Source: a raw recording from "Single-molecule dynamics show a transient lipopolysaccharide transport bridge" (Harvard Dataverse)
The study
The authors use single-molecule TIRF microscopy of bacteria (inferred to be live Escherichia coli) carrying one dye-labelled subunit of the machine (LptA, B, C, D or E) that carries lipopolysaccharide (LPS) from the inner to the outer membrane. The collection has fast recordings for tracking, slower ones for spot lifetimes, and some strains or treatments with controls.

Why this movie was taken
It is one of many lifetime recordings, here of untreated cells. Grey is labelled LptB, the cytoplasmic ATPase of the inner-membrane complex; tag and dye are unknown. Single panel, no stimulus recorded. 150 frames, 0.50 s apart, 0 to 74.8 s, the start of a 200 s recording; exposure unknown. The crop is a spot-rich 30.7 µm square, 0.080 µm per pixel. Only the cell side next to the coverslip is lit, and cell outlines are not shown. Frames were lightly smoothed, with a static background subtracted and fixed contrast (brightest objects saturate); no bleach or drift correction. Spots are diffraction-limited and can vanish by bleaching, blinking or leaving the lit zone; some may be dye on the glass. Brightness and spot counts cannot be compared between movies.

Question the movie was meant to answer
How long do individual LptB spots stay visible at one place in untreated cells, and how do they behave over that time?

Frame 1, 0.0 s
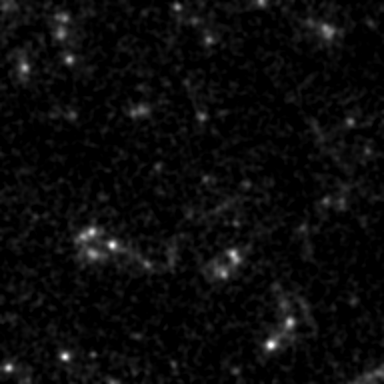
LptB is the motor of the machine that carries LPS to the cell surface. In work on E. coli, two LptB subunits sit on the cytoplasmic face of LptF and LptG, and their ATP cycles lift LPS out of the inner membrane and push it through LptC onto a bridge of LptA, which leads to LptD and LptE in the outer membrane. A complete bridge should tether LptB to the slow-moving outer membrane, whereas an unbridged LptB2FGC complex should diffuse in the inner membrane. Time spent at one place can therefore report on how long bridges last, although bleaching also ends spots.

At the start, some labelled LptB is concentrated enough to give discrete diffraction-limited spots. Several group within patches a few micrometres long, probably single cells or touching neighbours, where bright foci sit on a weaker, elongated haze. That haze may be LptB moving too fast to resolve, out-of-focus molecules or autofluorescence. The brightest foci could hold several labelled subunits, since LptB works as a dimer and complexes may lie closer than the resolution limit. Isolated spots with no surrounding haze could be sparsely labelled cells or dye on the glass. One frame cannot show which molecules are held in place.

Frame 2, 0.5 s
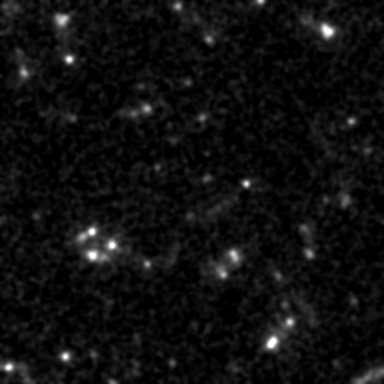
Most of the brighter LptB foci hold their place over this half second, while a minority change as if their molecules were free. Three foci in the left-hand group, the pair near the centre and the lower-right pair stay within about a spot width. An inner-membrane complex diffusing at perhaps 0.05 µm²/s (an assumed value) would typically move about 0.3 µm in this time, so staying put fits LptB held in a bridge. One interval cannot exclude slow diffusion, though, and isolated fixed spots could still be dye on the glass.

Elsewhere, at upper left, one of two neighbouring foci about 1 µm apart disappears while the other becomes brighter and more compact. LptB may have moved between them, but blinking plus a separate arrival would look the same. A focus also appears within a faint elongated haze on the right, perhaps a mobile LptB that has slowed enough to resolve. Another brightens at a site already faintly marked near the centre, so recovery from a dim dye state is as likely there as new binding.

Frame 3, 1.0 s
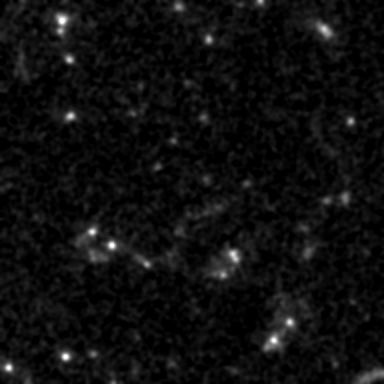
Individual LptB molecules now part ways: some stay fixed while neighbours, apparently in the same cell or an adjoining one, lose their place. In the left-hand group, two foci hold position within a spot width, as LptB tied into a bridge would. The third, bright and compact half a second ago, gives way to weak, spread signal. Release of LptB into the inner membrane would smear it this way, but bleaching could also leave the haze of other molecules already there.

The focus at the upper left edge likewise becomes a faint streak about 2–3 µm long, roughly a cell length, and the brightest upper-right focus dims and elongates. Both fit LptB moving during the exposure. Two foci at upper left gain signal, one at a faintly marked site, so fresh capture and dye recovery are both possible. The central focus that had brightened falls back to dim at the same site, making flicker more likely there than a lasting bridge.

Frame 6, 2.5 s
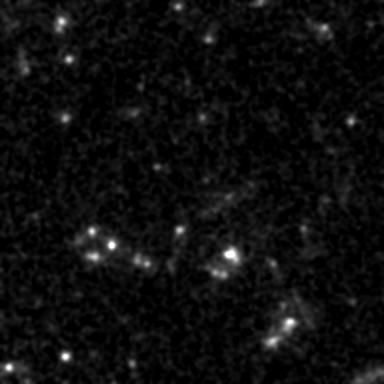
LptB appears to keep switching between mobile and held states. Near the centre, a focus sharpens at the end of a faint, cell-length streak by 1.5 s and stays there through 2.5 s, as expected if a diffusing inner-membrane complex were caught by a bridge; dye recovery at this faintly marked site would look the same. In the left-hand group, two LptB foci remain fixed, while the third stays diffuse until about 1.5 s and then condenses again. Irreversible bleaching therefore no longer accounts for all of its earlier loss, though blinking or a second molecule could.

Other LptB seems free: a weak focus between the central and lower-right groups is visible at 1.5 s, missing at 2.0 s and seen again nearly 1 µm away, probably the same molecule or another passing through. The lower-right pair holds, but its brightness shifts toward the upper focus and both elongate, suggesting that several labelled LptB molecules overlap there.

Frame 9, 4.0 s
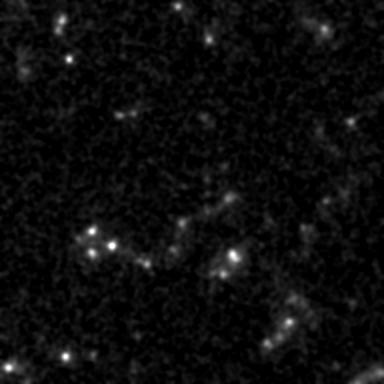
LptB holds at some sites and lets go at others within a second or two, as expected if bridges form and break independently. The central focus suspected of being caught lasts from 1.5 to 3.0 s, then spreads into faint haze at 3.5 s. By 4.0 s a weaker focus sits about 0.6 µm away, with another farther along the same streak. Release into the inner membrane followed by brief slowing fits best, though blinking plus different molecules could mimic it.

An isolated upper-left focus shifts by roughly 0.5 µm between 2.5 and 3.5 s, dims and is lost by 4.0 s. Bleaching in place would not move it, so this one was probably mobile LptB in a sparsely labelled cell rather than dye on the glass.

Two LptB foci in the left-hand group still stay put, while the third becomes compact and creeps about 0.3 µm, perhaps because unresolved molecules there change their relative brightness. In the lower-right group, the lower focus weakens and the pair breaks into a chain of dimmer foci, supporting several overlapping emitters.

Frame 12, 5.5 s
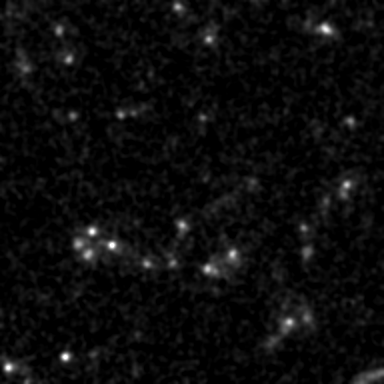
In the central pair, one LptB focus is lost while another takes over beside it. The lower focus is still defined at 4.5 s, becomes broad haze beside the upper focus at 5.0 s, then a compact focus sharpens about 1.4 µm away at 5.5 s. Breakage of a bridge, diffusion in the inner membrane and recapture could do this. However, a weak third focus was already visible between the two sites, about 0.6 µm from the new one, so a different LptB is at least as likely. The upper focus dims without moving, as expected if some of several labelled LptB molecules bleached while the rest stayed tethered.

In the left-hand group, two LptB foci still hold, while the third blurs and is replaced by two foci roughly 1 µm apart, supporting several exchanging molecules there. At the bend of the central streak, the focus present at 4.0 s stays put through 5.5 s, so its hold outlasts the brief slowing I suggested, while the one farther along smears after 5.0 s. Beside the lower-right group, LptB condenses from haze at 4.5 s and remains through 5.5 s, probably a new capture.

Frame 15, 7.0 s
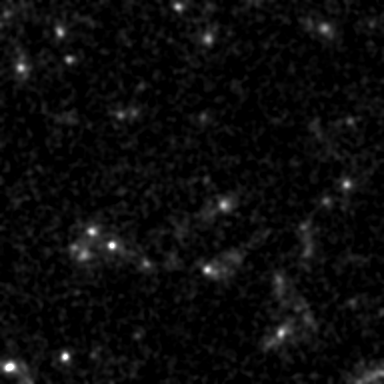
LptB seems to exchange between a mobile pool and holding sites along the cell. At the bend of the central streak, the focus held since 4.0 s stays compact through 6.0 s, blurs at 6.5 s and is gone at 7.0 s, while another emerges farther along the streak at 6.5 s and sharpens by 7.0 s. These sites are nearly 4 µm apart and both carry signal at 6.5 s, so loss of one LptB and capture of another fits better than one molecule relocating.

In the central pair, one focus holds while its partner smears and fades between 6.0 and 7.0 s. The pair loses about one focus's worth of signal, so bleaching is as likely as release. The probable capture beside the lower-right group dims but still marks the same place at 7.0 s. That group's main focus shifts about 0.4 µm at 6.5 s and about 1 µm in all by 7.0 s, suggesting either release and slow diffusion or a different emitter taking over.

Two LptB foci in the left-hand group still hold after 7 s, so visible holds span a wide range.

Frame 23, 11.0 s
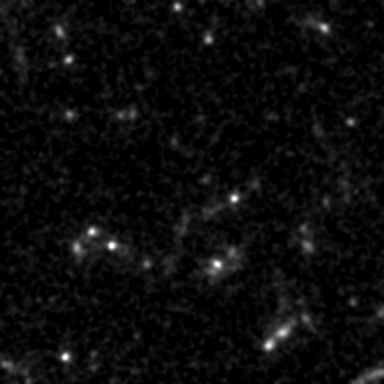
LptB in the central cell passes from held to loose and back to held. The focus that sharpened on the streak at 7.0 s loosens from 7.5 s and smears along much of a cell length by 8.5 s, so that capture was brief. Its weak maximum creeps along the streak until a focus reappears at 9.0 s about 0.9 µm away, is compact by 9.5 s and holds to 11.0 s. One LptB diffusing slowly in the inner membrane to a new bridge fits, though another labelled molecule could have been the one caught.

The last held focus of the central pair is also lost by 7.5 s, leaving weak haze for about two and a half seconds. Signal there then rises by about half by 11.0 s as a focus forms, so an LptB entered the lit zone or its dye recovered; condensing haze alone would not add signal. In the lower-right group, LptB gathers at a second site about 1.3 µm from a persistent focus.

At the right, a steady focus disappears between 9.5 and 10.5 s, leaving only weak haze, so bleaching and release are both possible. Two left-hand foci still hold after 11 s.

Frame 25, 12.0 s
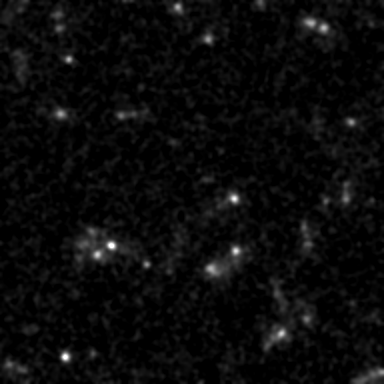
One of the two long-held LptB foci in the left-hand group finally gives way, after at least 11.5 s at one place. It is still compact at 11.5 s, but by 12.0 s only weak signal remains there and haze spreads over the neighbouring area, while the other focus holds. Bridge breakage would send LptB into the inner membrane like this, but bleaching could also explain the loss, because the third focus smears at the same time and could supply the haze. A new focus sharpens nearly 2 µm away. Its weak precursor was already present at 11.5 s, so it probably began with another LptB.

The central pair's condensed signal shifts about 0.5 µm and broadens by 11.5 s, favouring loose or mixed LptB over one firm bridge, while its partner sharpens by 12.0 s. At upper right, haze beside a held focus condenses into a second one, a possible capture. The lower of the two lower-right foci fades to haze. The focus recaptured on the central streak has now held about 2.5 s.

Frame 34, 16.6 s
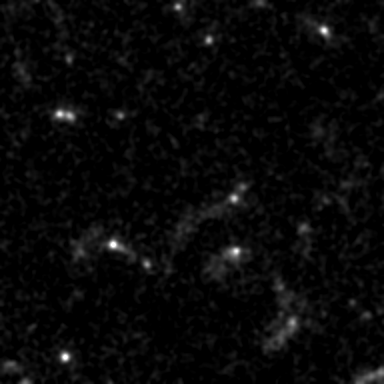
LptB now shows held and mobile behaviour side by side within what look like single cells, as expected if only some complexes are tied into bridges. On the central streak, the recaptured focus has stayed put for about 7 s, outlasting earlier holds there, while weak signal along the streak keeps redistributing. Such local pinning argues against the whole cell simply being still.

In the central pair, one focus holds from 12.0 to 16.6 s. Its partner loosens into haze by 13.1 s and regains only weak, brief definition, probably through loose LptB exchanging or slowing rather than lasting capture.

In the left-hand group, the persistent focus steps about 0.15 µm between 15.1 and 15.6 s and stays at the new position, while a fixed spot elsewhere does not move. Either the tethered complex hopped, or a second LptB took over beside the first, so its long stay is no longer one unbroken hold. The other focus present at 12.0 s dissolves by 13.1 s. A third, about 0.9 µm from the persistent one, is distinct at 16.1 s and smeared by 16.6 s, too brief to call a bridge. At upper left, LptB gathers beside a held focus from 15.1 s, a possible capture. At the right, an isolated focus fades by 14.1 s without obvious haze, so bleaching is plausible.

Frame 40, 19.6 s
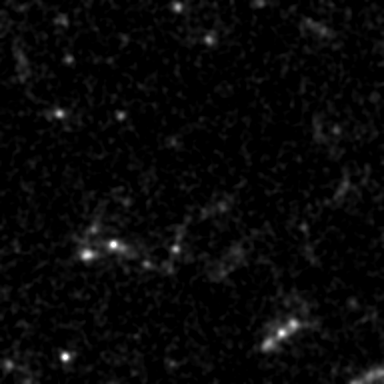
LptB leaves several held sites within about a second and a half, but the frames do not settle whether it was released or its dye bleached. On the central streak, the focus recaptured at 9.0 s is gone by 17.1 s, a hold of about 8 s, and the nearby haze does not brighten as it goes. Another appears at the streak's far end at 17.1 s, sharpens by 18.1 s and holds to 19.6 s. These sites are about 6 µm apart, too far for one membrane complex to diffuse in half a second, so a different LptB was probably caught.

The central pair's held focus dissolves at 18.1 s after roughly 5.5 s. A focus nearly 2 µm away at 18.6 s fades within one frame, more like slowing than bridging, and the pair's signal has halved by 19.6 s, so bleaching or loss from the lit zone contributes. The upper-right focus elongates into a streak by 17.6 s, and the upper-left possible capture is lost by 17.1 s, after about two seconds.

In the lower-right group, LptB condenses from shifting signal into three foci by 19.6 s. The persistent left-hand site stays occupied, while a bright neighbour has only just appeared.

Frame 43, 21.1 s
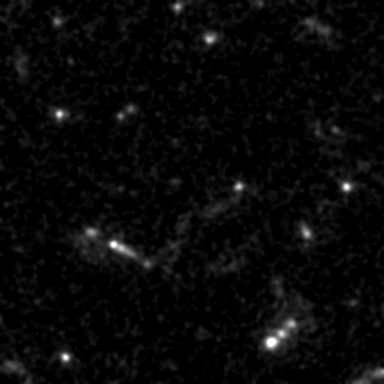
LptB is captured at several new sites over this second and a half, while an earlier hold ends. At the right edge, a faint streak resolves into two foci about 1.2 µm apart by 20.1 s. The upper one then stays fixed and sharpens as the lower fades, perhaps because mobile LptB became tethered there. In the lower-right group, three foci about 1 µm apart hold nearly in place. The lowest brightens strongly by 21.1 s as its neighbour dims, so LptB is probably accumulating there.

On the central streak, the focus held since about 17–18 s smears at 20.1 s and is lost by 21.1 s. Another sharpens about 7 µm away, too far to be the same molecule.

In the left-hand group, the bright newcomer dissolves into haze by 20.1 s, more like slowing than bridging. The persistent focus holds beside a roughly 3 µm streak of probably mobile LptB. At upper left, a second focus emerges beside a fixed isolated one, making a sparsely labelled cell likelier there than dye on the glass.

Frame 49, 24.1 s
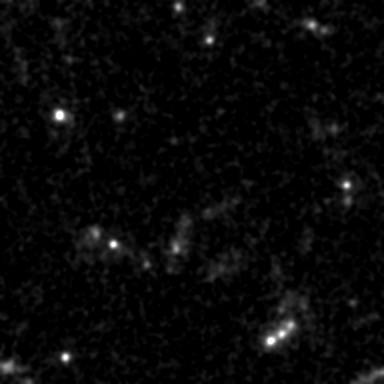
LptB keeps turning over between held and mobile states, and some sites outlast their brightness changes. In the lower-right group, signal peaks at the middle focus at 21.6 s and the upper one at 22.1 s, yet all three foci lie at nearly the same places at 24.1 s. Labelled LptB may exchange at neighbouring bridges, or fixed emitters may blink; the accumulation I suggested at the lowest site did not last.

A focus on the right stays compact to 22.1 s, then gives way to a faint streak by 23.1 s. Its signal declines steadily as it spreads, so release and bleaching are both possible. The central streak's focus also fades by 22.6 s. Another appears about 7 µm away at 23.1 s and lasts to 24.1 s, probably a different LptB. The angle in the haze between them suggests adjoining cells.

In the left-hand group, mobile signal condenses beside the persistent focus at 21.6 s, creeps away and disappears at 24.1 s, so it was probably loosely held. The persistent site has now been occupied for about 24 s, the last 8.5 s at one fixed position.

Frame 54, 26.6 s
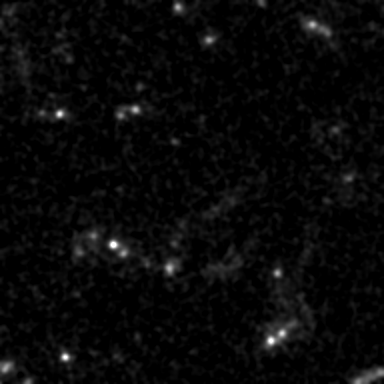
LptB at upper left stops looking like a single tethered unit. The bright focus, fixed at one place since about 12 s, elongates at 24.6 s and by 25.1 s resolves into that fixed focus and a weaker satellite about 1.1 µm away, which creeps outward to about 1.4 µm and fades by 26.6 s. One of several labelled LptBs probably slipped loose while others stayed bridged, although a passing molecule could also have slowed there. A neighbouring focus gains a similar companion from 25.6 s.

In the left-hand group, LptB beside the persistent focus dissolves at 25.6 s. Several weak foci follow, one of which drifts from about 0.7 to 1.0 µm from the persistent focus. Such movement favours loose LptB over bridging. The persistent focus itself has not moved since its small step at 15.6 s.

Near the lower-right group, LptB condenses from a streak by 25.6 s and holds to 26.6 s, a possible capture, while the group's uppermost focus fades into haze. The right-hand focus elongates at 26.1 s and leaves only weak signal; its brightness drops as it spreads, so release and bleaching are both possible. On the central streak, a focus has only just sharpened.

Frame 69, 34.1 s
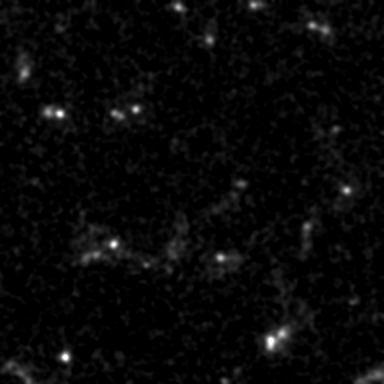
LptB now returns to some of the same places it has left, so capture may recur where bridge partners are concentrated. At the upper-left edge, a focus sharpens at 28.1 s, disperses into cell-length haze by 30.1 s and re-forms within a spot width at 34.1 s. A right-hand focus is clear at 30.1 s, lost at 33.1 s and back nearly in place at 34.1 s. Blinking could explain that one, but fits the upper-left dispersal less well.

Near the centre, only haze is visible until 31.6 s; a focus then forms at 33.1 s and holds to 34.1 s beside remaining haze, a probable capture. The central streak's focus had dispersed by 28.1 s, and the possible capture near the lower-right group is also gone by then. Foci recur in the same haze at 29.1–30.1 and 33.1 s, suggesting brief stops.

Some LptB stays put throughout. The persistent left-hand focus keeps the position taken at 15.6 s while its surroundings rearrange, the bright upper-left focus has held its place for about 22 s, and two lower-right foci for about 14 s. At upper left, the companion seen from 25.6 s remains, resolving into two foci, so several labelled LptBs probably share that site.

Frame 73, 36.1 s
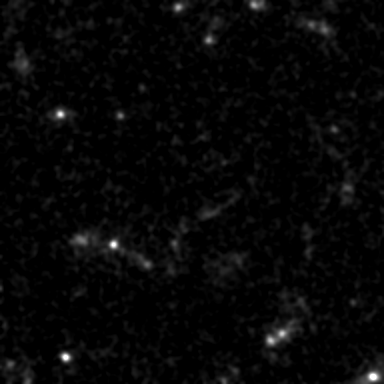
LptB foci at fixed sites now end both gradually and abruptly. The probable capture near the centre loosens at 34.6–35.1 s and is only broad haze by 35.6 s, after a hold of about 1.5–2 s. Local signal falls back to what it was before the focus formed, so bleaching or loss from the lit zone fits as well as release into the inner membrane. At upper left, the companion focus stays sharp until 35.1 s and is gone by 35.6 s with no obvious haze, while its paired neighbour drops to one weak focus. Bleaching or blinking is likelier there, though fast release could spread too thin to see.

At the upper-left edge, signal disperses at 34.6 s, sharpens about 0.9 µm away at 35.1 s and spreads again, so the return I took as possible recapture was probably only a brief stop. The right-hand focus splits into two about 1 µm apart before fading to haze. In the lower-right corner, a bright focus condenses within an existing streak at 36.1 s, too new to call a bridge. The persistent left-hand focus keeps its position beside shifting, mobile signal.

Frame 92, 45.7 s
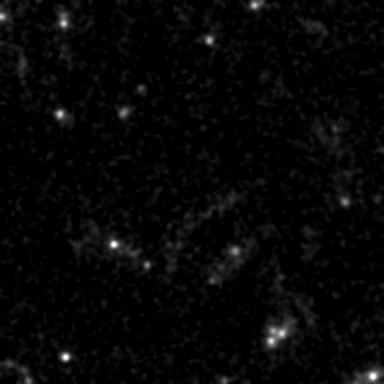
LptB is caught and lost almost in parallel in two neighbouring cells near the centre, while a newer site turns out to be durable. By 41.2 s one focus condenses at the bend in the central streak and another in the nearby haze. Both keep their places at 42.7 s and are gone by 44.2 s. Short-lived bridges could do this, and the shared timing is probably chance. A further focus was already present about 1.3 µm from the second site before that site emptied, and by 45.7 s it sits about 1.8 µm away, so it was another LptB rather than the released one recaptured.

The lower-right corner focus, too new to judge at 36.1 s, stays in place to 45.7 s, so tethered LptB now looks likelier than a brief stop. The persistent left-hand focus also holds. In the lower-right group, two foci have kept their sites since about 20 s and a third joins by 45.7 s.

A top-edge focus, fixed since the start, vanishes after about 40 s. Its steady brightness drops abruptly without haze, as expected if one dye bleached, so 40 s is a minimum for that hold. At upper left, a focus appears at 42.7 s and stays within a spot width to 45.7 s while a second beside it comes and goes, a possible capture.

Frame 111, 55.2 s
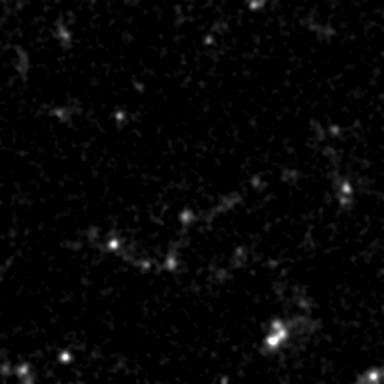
LptB at the bend of the central cell shows a loose-to-fixed-to-loose sequence. A focus sharpens from haze by 47.2 s, shifts about 0.5 µm, stays put at 48.7 and 50.2 s, then gives way to streaked signal by 52.2 s. By 53.7 s a focus re-forms about 0.9 µm away, and another joins nearly 4 µm off at 55.2 s. Short bridging, release and recapture fit, though different molecules may be involved.

The left-hand group suggests stable sites amid this traffic. The persistent focus has kept one position for about 40 s, and a dimmer focus stays 3.1 µm from it as brighter neighbours come and go, so tethering there is likely.

At upper left, two overlapping foci about 0.7 µm apart repeatedly merge and separate, then both are lost between 53.7 and 55.2 s. One of them had stayed at one place since about 12 s, a hold of about 43 s. Signal drops stepwise and the haze gains none of it, so bleaching is at least as likely as release. A nearby focus is fixed from 50.2 s, a probable capture. The lower-right corner focus has now held about 19 s, strengthening the case for tethering.

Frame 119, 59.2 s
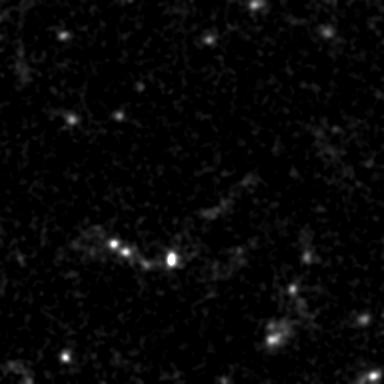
The long central cell seems to gather LptB at one site while losing it at another. The lower focus at the bend sharpens by 55.7 s and keeps its place to 59.2 s. The upper one, nearly 4 µm away, loosens, is briefly joined to it by a streak at 57.2 s, and is only haze by 58.7 s. The lower focus brightens and elongates at 57.7 and 59.2 s, so a second labelled LptB may have stopped beside the tethered one, though dye recovery could contribute.

In the lower-right group, the upper foci are lost between 55.7 and 56.7 s, one of them after about 36 s at one place, while the lowest stays. The group loses about a third of its signal at once, so bleaching is at least as likely as release. Above it, a focus is fixed from 55.7 to 59.2 s, a probable capture.

At upper left, an LptB focus appears by 57.7–58.7 s about 0.9 µm from the long-held one that was lost, probably a different molecule, so that earlier loss could still be bleaching; its neighbour has held about 9 s. The persistent left-hand focus still holds as a new one sharpens 1.2 µm away. The right-hand focus, fixed to 57.7 s, is lost by 58.7 s without lasting haze, through bleaching or release.

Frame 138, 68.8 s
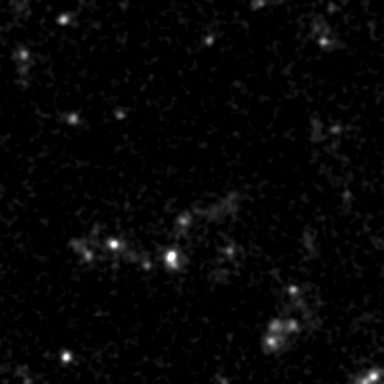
LptB gathers again where it had been lost, while firmly held sites endure. At the central bend, haze sharpens into a focus by 62.2 s and stays fixed to 68.8 s while signal beyond it remains spread, so one LptB was probably captured from the mobile pool. The lower focus, in place since about 55 s, shifts its peak by about 0.5 µm near 64 s and resolves at 65.8 s into two emitters roughly 0.7 µm apart. A second LptB beside the first, now the brighter of the two, explains this better than one molecule moving.

In the lower-right group, upper foci re-form from 62.2 s around the persistent lowest one, so new LptB arrived there or dye recovered. The capture above them has also held about 13 s.

At upper left, one focus creeps about 0.5 µm while dimming, is gone by 62.2 s, and a focus appears within about a spot width of its earlier place at 67.3 s. The creep suggests loose LptB, so a new arrival is as plausible as blinking. Its neighbour holds to about 19 s.

The persistent left-hand focus keeps its position as brief neighbours come and go; the lower-right corner focus reaches about 33 s. Tethering fits both.

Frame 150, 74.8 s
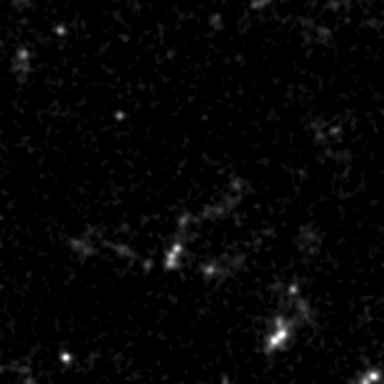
The longest-held LptB finally leaves its place. The persistent left-hand focus is bright until 72.3 s, dims in place at 72.8 s and is gone by 73.3 s. One intermediate frame is what a single loss partway through an exposure would give, and the surrounding haze does not brighten, so bleaching is likelier than release. It had kept one position since 15.6 s, so about 57 s is a minimum for that hold. An isolated focus at upper centre, fixed since the start, is lost at nearly the same time, also without haze. The dimmer left-hand focus remains after a bright neighbour appears briefly beside it.

At the central bend, the lower focus opens into a chain of two, then three emitters spanning about 1.3 µm by 74.8 s. Several LptBs therefore sit near one another, some probably loosely held; the upper focus dims but stays, after about 12 s.

At upper left, the recently returned focus is gone by 69.8 s, again without clear haze, so blinking or bleaching is plausible; its neighbour reaches about 24 s. Another is lost after 72.8 s, and one appears 0.9 µm away at 74.8 s, consistent with recapture or another LptB. The upper-right focus fades after 73.8 s. The lower-right corner focus endures, near 39 s.

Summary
LptB powers LPS transport. Complexes bridged to the outer membrane should be nearly immobile, while unbridged ones should diffuse in the inner membrane. In other work, a colicin linking the inner-membrane protein TolA to an outer-membrane protein slowed it to outer-membrane mobility (PMC5852019). Fixed LptB foci and weak, cell-length haze coexist throughout, as this scheme predicts. Binding partners were not imaged, so bridging is inferred, and the inner-membrane protein TonB can be confined too (PMC5147803).

On the central streak, one focus loosened by 8.5 s. Another condensed nearby at 9.0 s, held for about 8 s and was gone by 17.1 s. Other sites lasted much longer. The persistent left-hand site was occupied from 0 s to about 73 s, but its focus stepped about 0.15 µm between 15.1 and 15.6 s, so this is a stay of about 15 s followed by one of about 57 s.

Late in the movie, several labelled LptBs gathered at the central bend, forming a chain of emitters by 74.8 s. Total signal fell by nearly 60%, haze more than foci, and a second untreated LptB recording lost about half. Progressive bleaching explains this, so no shift between held and mobile states can be judged.

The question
The movie answers partly. Visible holds ranged from about 1–2 s (near the centre, 33.1–35.1 s), through 5–13 s, to about 36 s (lower-right group), 40 s (top edge), 43 s (upper left), 39 s (lower-right corner, unfinished at 74.8 s) and 57 s (left-hand group). An isolated upper-centre focus stayed for about 73 s. Held LptB usually kept within a spot width. Several long holds ended with signal lost and no gain in nearby haze, as bleaching would do, although release to the unlit side of the cell could look similar. Some brief foci, such as the left-hand newcomer at 19.6–20.1 s, spread with their signal retained, which favours mobile LptB.

These are apparent lifetimes. Bleaching shortens them, unresolved exchange can lengthen them, and the window cuts off the longest. An isolated lower-left spot present throughout may be dye on the glass. These selected foci give a range, not a mean or distribution.

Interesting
1. LptB foci recur at old sites: a right-hand site was occupied at 5.0–9.5 s and again at 20.1–26.1 s, and a central-pair site at 12.0–17.6 s and briefly at 45.7 s, each within a spot width. Bridge partners may persist there. Confidence is low to moderate, since blinking or chance could contribute. Two-colour imaging with LptD, and comparison with randomised positions, would test this.

2. Brief and very long holds coexist, even in one group. They could reflect incomplete and complete bridges, or different ATPase states. The range is clear, but separate classes are uncertain. Lifetimes measured at several frame intervals would correct for bleaching. ATPase-defective LptB and LptA or LptD depletion would test the cause.

3. Several LptBs gather within about 1.5 µm at the central bend and in the lower-right group, where foci are lost and re-form. This could mark local clusters of transport machines. Multiple emitters are likely, but functional clustering is a guess. Counting bleaching steps and super-resolution imaging with cell outlines would help, as would mapping LPS insertion.

